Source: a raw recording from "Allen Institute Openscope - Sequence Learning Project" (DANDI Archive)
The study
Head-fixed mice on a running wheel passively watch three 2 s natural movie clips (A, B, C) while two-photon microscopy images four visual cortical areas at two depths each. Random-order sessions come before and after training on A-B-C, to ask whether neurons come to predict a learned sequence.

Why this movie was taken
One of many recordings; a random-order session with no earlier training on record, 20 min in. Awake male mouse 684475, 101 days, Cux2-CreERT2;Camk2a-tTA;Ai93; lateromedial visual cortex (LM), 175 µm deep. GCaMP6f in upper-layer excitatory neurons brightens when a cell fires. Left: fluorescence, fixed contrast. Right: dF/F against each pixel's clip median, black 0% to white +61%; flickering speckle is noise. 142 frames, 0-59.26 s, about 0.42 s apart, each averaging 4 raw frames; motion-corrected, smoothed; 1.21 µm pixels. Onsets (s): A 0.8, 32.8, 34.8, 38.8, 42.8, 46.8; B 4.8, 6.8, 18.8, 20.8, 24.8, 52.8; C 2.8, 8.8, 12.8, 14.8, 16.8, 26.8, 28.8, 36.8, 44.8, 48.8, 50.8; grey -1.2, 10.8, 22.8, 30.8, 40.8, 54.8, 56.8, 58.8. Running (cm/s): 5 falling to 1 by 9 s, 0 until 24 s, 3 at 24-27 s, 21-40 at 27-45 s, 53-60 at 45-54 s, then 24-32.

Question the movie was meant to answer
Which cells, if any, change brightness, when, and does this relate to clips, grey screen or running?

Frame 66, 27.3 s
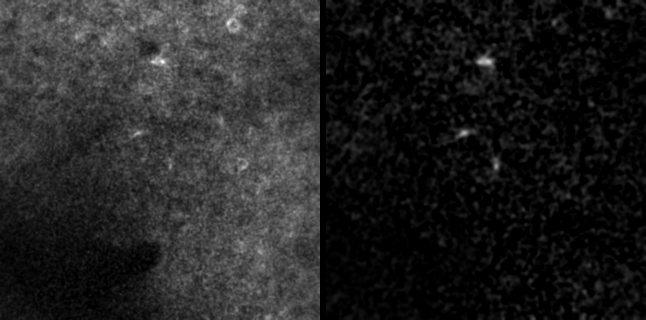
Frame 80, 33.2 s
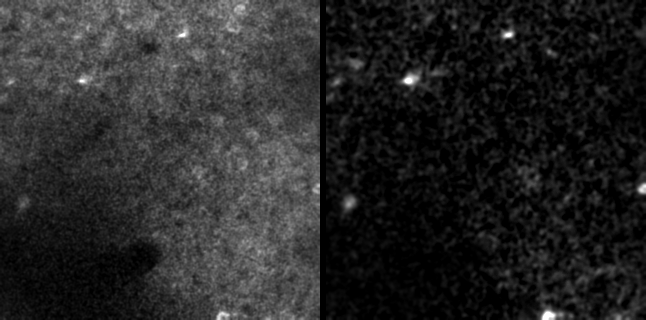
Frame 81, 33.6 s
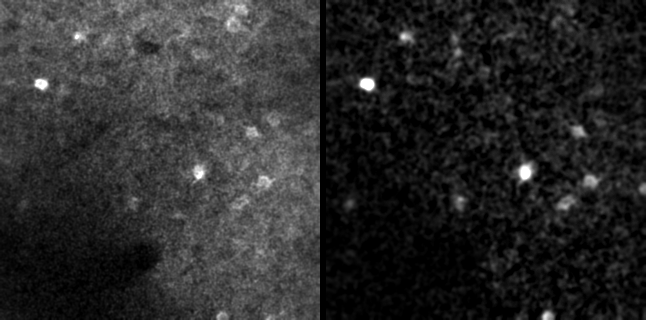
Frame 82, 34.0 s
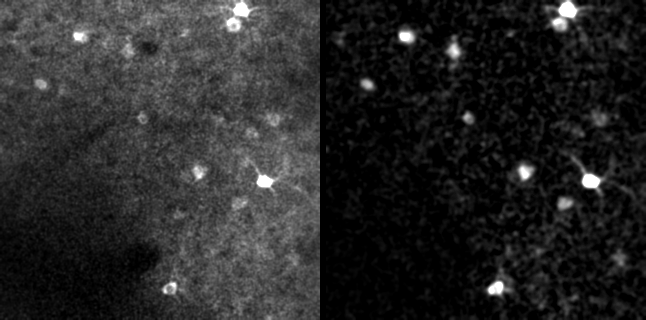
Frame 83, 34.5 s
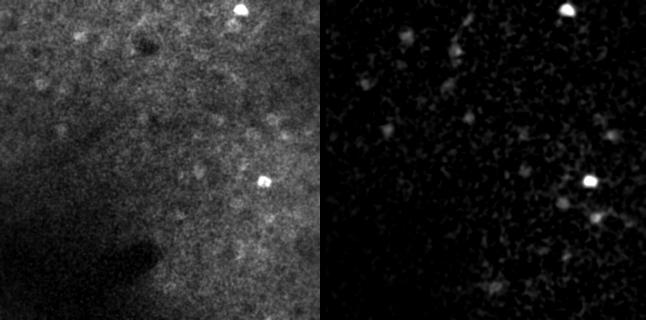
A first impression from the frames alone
The unusually strong A response comes on the first A after about 30 s without that clip. The A at 32.8 s recruits about twice as many sites as the other A clips (from the notes) and includes a right-of-centre soma that nearly fails in the other five. The summary dismissed recovery from adaptation because A at 42.8 s also followed grey. That excludes recovery during grey, but not clip-specific recovery or a rarity response: A had not been shown since 0.8 s, whereas the later A clips came 2-4 s after the previous A offset or directly after it. Stimulus-specific adaptation and deviance responses are known in visual cortex. Here the effect would be tied to how long a particular clip has been absent. Running onset, an arousal burst or chance remain possible, since this is one event.

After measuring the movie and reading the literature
One strong response, but no link to absence
A patch of mouse visual cortex did respond more strongly to one showing of a film clip that had been absent for 32 seconds, but a second clip returning after 28 seconds got no clear boost and five recordings together showed no such rule, so the mouse's state or ordinary variation between showings is the simpler account, though the cause is untested.

The test that decides the idea came out against it, and two others could not be run: pupil size is not available, and one minute per recording holds only one gap over 30 s.

Seen: when clip A returned at 32.8 s, this LM field gave the strongest of its six A responses. In 16 A-tuned sites selected without this trial, it was 1.62 times the mean of the other five A clips, which ranged from 0.59 to 1.26. The excess survives other windows and interpolation, so averaging four raw frames did not produce it, and image shifts stayed within 0.3 px. Against A at 46.8 s the difference is not significant (p=0.13).

The claim of twice as many sites does not hold. Counts of 21 against 8-15 fall to 15 against 7-15 when sites are chosen without the event; only strong responders stay in excess. One of the four named cells is saturated in all six A clips. Nor is the rise confined to A cells: 48 of 66 other sites were above their mean for other A clips, and the background was the brightest of any stimulus. A broad rise fits a state change better than a clip-specific one.

If absence set the response, B after 28 s should also be strong. It was 1.09; B after 2 s gave 1.30 and 0.69, and after 4 s 1.13. Over five random-order movies the correlation with time since the same clip was -0.04 (p=0.66, n=82), and with running, grey and time as covariates the term stayed null (p=0.41). Clips absent for 12 s or more exceeded their usual response in 8 of 18 trials, against 21 of 44 after 4 s or less. Going the other way, one movie in area AM had 6 of 7 such trials above 1, and one in PM had a near-significant trend in raw counts (p=0.055). A rule special to A, LM or gaps over 30 s is untested.

Inferred: running, preceding grey and shared gain together. Running had the strongest term but only p=0.064, was faster at 46.8 s, and grey also preceded A at 42.8 s with a smaller response. Chance cannot be separated: trials of 1.9-2.2 times occurred after 2-4 s gaps.

The nearest opened paper ties V1 response size to stimulus probability; running modulation in LM and variable gain to repeated movies are also published. No source paper was found. A real event, a cause not supported, low interest.

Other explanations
1. Clip-specific recovery or rarity response: about 8%. For: longest gap (32 s) and strongest A in the movie; rec_16015014 has 6 of 7 long-gap trials above 1. Against: B after 28 s gives 1.09x, while B after 2 s gives 1.30x and 0.69x and B after 4 s gives 1.13x; B after 12 s gives 0.53x; r=0.16, p=0.47 in this movie (n=20), r=-0.04, p=0.66 pooled (n=82), r=-0.075, p=0.42 without this event; with covariates, pooled coefficient -0.07, p=0.41; trials after 12 s or more: 8 of 18 above 1, mean 0.81, against 21 of 44 and 0.93 after 4 s or less. In V1 of the same mouse and session: B after 18 s 0.26x, B after 2 s 2.03x. An effect special to A or to gaps over 30 s is untested (1 trial). The rise in non-A cells also argues against a purely clip-specific effect.
2. Brief arousal or startle burst: about 30% alone (inside the best account). For: broad rise and 6 sites active 0.4 s after onset, against 0-3 in other A clips. Against: running began 6-9 s earlier, so not a running-onset response (record); no pupil.
3. Grey before A alone: about 10%; A 42.8 s 1.16x and A 0.8 s 0.59x both followed grey.
4. Focus or motion change as the whole cause: about 5%; shift at most 0.3 px, dark region near 1.01, but a texture dip at frame 82.
5. Site selection on the largest event: explains most of the Z>5 count excess, not the amplitude.

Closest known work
Nearest opened: PMC10724159 (in part): in mouse V1, population response magnitude is a power law of stimulus probability. Same: rarer stimuli can give larger responses. Differs: V1, statistical environments, not time since one clip in LM.
PMC8967903 (opened in part): running tuning in V1, LM and other areas, natural movies included. Same: LM, state modulation. Differs: no clip-recency test; the sign varies by area.
PMC8397750 (opened in part): V1 responses to repeated natural movies are stable in time but variable in gain. Same: kind of change. Differs: V1, mainly week-to-week.
Search openings only, not opened: PMC12803279, PMC13648692, PMC10684504.
Left as new: only an untested idea that clip-specific recovery in LM could need more than about 28 s of absence.

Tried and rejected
Tests the claim needs: (a) response against time since the same clip: run, came out against it; (b) the same with preceding grey, running and time as covariates: run coarsely, against it; (c) pupil and fine running: cannot be run, not in the data given; (d) full session with repeated gaps over 30 s: cannot be run, one minute per movie.
My first draft said non-A cells were not raised; tested directly, 48 of 66 were, so that claim is withdrawn. My first draft also scored the other A clips against means that contained this trial; a common denominator raises them (0.59-1.26).
Averaging and excerpting: 4-frame averaging gives 4 or 5 frames per window; other windows and interpolation keep the excess, so averaging did not make it. The dF/F median baseline is shared by all trials. The one-minute excerpt hides the gap before A at 0.8 s and leaves one long A gap. Of sites active at this A and no other A (16), about ten are at Z 5-6 during a field-wide brightening and are not counted as recruits.

